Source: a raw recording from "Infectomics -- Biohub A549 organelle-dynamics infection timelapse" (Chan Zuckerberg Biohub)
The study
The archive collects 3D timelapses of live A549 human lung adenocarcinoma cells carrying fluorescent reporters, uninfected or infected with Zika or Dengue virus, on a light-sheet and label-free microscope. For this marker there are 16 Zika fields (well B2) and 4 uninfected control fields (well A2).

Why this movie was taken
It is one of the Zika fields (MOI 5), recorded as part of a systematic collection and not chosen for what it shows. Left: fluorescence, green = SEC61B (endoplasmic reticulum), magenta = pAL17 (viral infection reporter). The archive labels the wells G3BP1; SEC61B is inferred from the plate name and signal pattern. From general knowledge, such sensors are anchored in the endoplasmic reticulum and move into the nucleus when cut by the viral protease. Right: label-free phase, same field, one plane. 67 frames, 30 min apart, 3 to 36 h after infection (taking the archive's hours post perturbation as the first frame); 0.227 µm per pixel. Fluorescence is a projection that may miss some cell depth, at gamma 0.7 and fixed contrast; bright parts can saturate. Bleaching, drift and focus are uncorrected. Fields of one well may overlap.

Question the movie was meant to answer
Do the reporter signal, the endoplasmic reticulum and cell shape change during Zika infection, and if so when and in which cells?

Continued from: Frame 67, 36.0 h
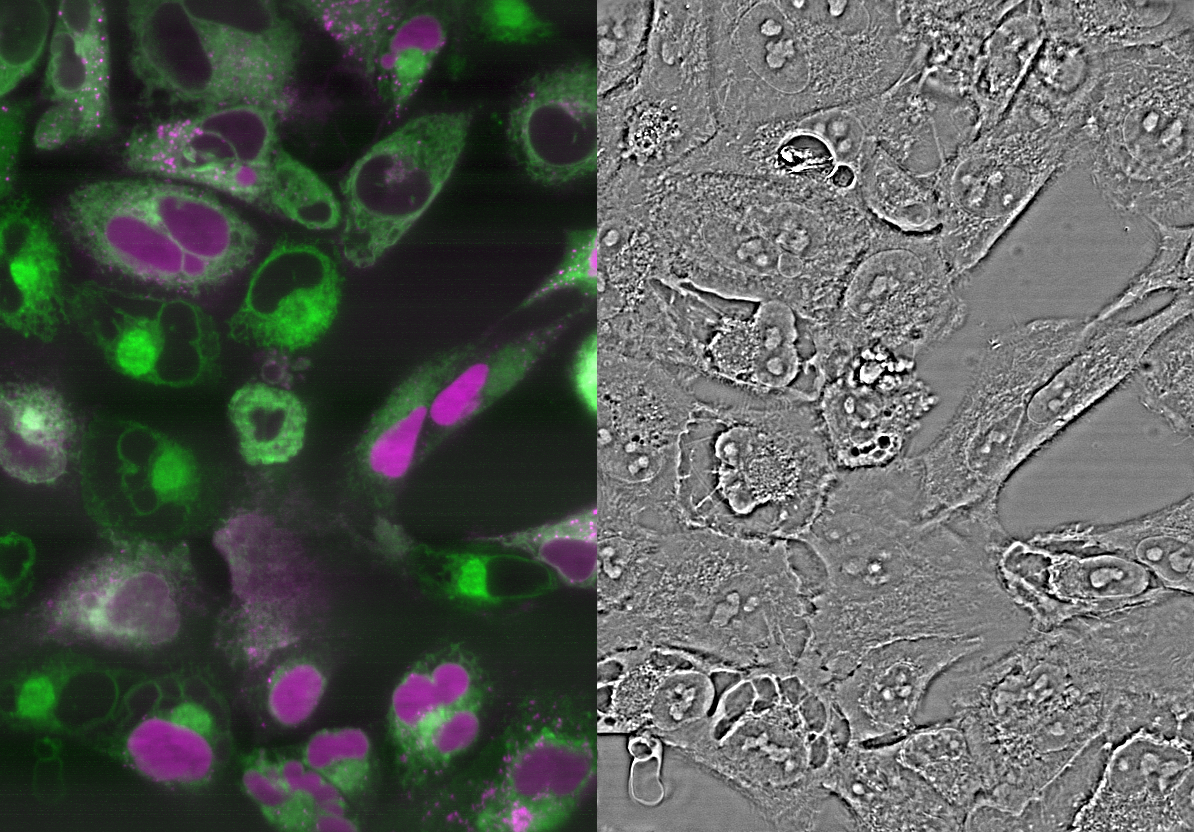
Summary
These A549 cells build an ER network marked by SEC61B, the membrane on which Zika is known to translate and replicate. The sensor probably stays on the ER until the viral NS2B-NS3 protease releases a nuclear-targeted fragment, as in a published reporter of this design (PMC9640912). At 3 h the networks are mostly diffuse, and nuclear sensor reflects uneven baseline expression. Until about 12 h the cells mainly move, remodel contacts and divide. In two neighbours in the lower group, ER gathers beside the nuclei by about 13-14 h, and nuclear sensor then rises from 14.5 h to a plateau near 19.5 h. The spindle cell's daughters and a migrating cell gain clearly from about 22-23 h and keep climbing, a multinucleate cell follows from about 27 h, and the migrating cell's sister from about 31 h. Sensor-poor cells also pack ER into dense juxtanuclear masses, the first clear by 16.5 h. From about 27 h, some cells bleb, shrink or retract, and large vacuoles appear beside one protease candidate from 34 h. Other candidates survive, and one divides at 33.5-35 h, with both daughters' nuclei refilling strongly. Divisions throughout repeatedly mix and restore the nuclear sensor.

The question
Largely yes, with limits. All three features change, but unevenly. Nuclear sensor rises in the cells above while it fades in other sensor-expressing nuclei. In three uninfected fields of one control well, strongly sensor-filled nuclei dwindle to none to two by 36 h, against about ten here and over twenty in another Zika field. Dense ER masses cover about 4% of cell area in both Zika fields at 36 h but about 1% or less in the controls, so both changes most likely come from infection. They also resemble the dense central ER where Zika replicates in other cells (PMC7708840). Shape tracks the sensor poorly: early rounding is largely mitotic, and most late blebbing or shrinkage occurs in cells with weak or no nuclear sensor. Retraction and vacuolation look infection-linked, but single deaths and prolonged rounding also occur in controls. Without viral staining, infection of each sensor-poor cell remains unproven.

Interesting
Dense ER masses can form before or without detectable nuclear sensor: in the lower pair they precede its rise. One patch disappeared during mitosis and a mass returned in one daughter by 22 h. They could be dynamic replication membranes or stress-related ER. I am confident of the remodelling and its link to infection, less so of its nature. Staining for dsRNA and NS3 with correlative electron microscopy would test this.

The protease candidate that divided refilled both daughters' nuclei to near its own level by 36 h. Cleavage is therefore compatible with mitosis, and cleaved fragment could be inherited, making a daughter positive without new protease activity. Confidence is moderate. A protease inhibitor added before division, with lineage tracking, would separate these.

The punctate cell stayed round from 7 to 11.5 h, then blebbed and left two daughters that kept several nuclear compartments without high sensor; one later became beaded and vacuolated. An uninfected control cell also stayed round for at least four hours, so pre-existing instability or light stress could suffice. The delay is clear, its cause uncertain. Compare mitotic length and chromosome segregation using a histone marker in infected, mock and low-light cells.

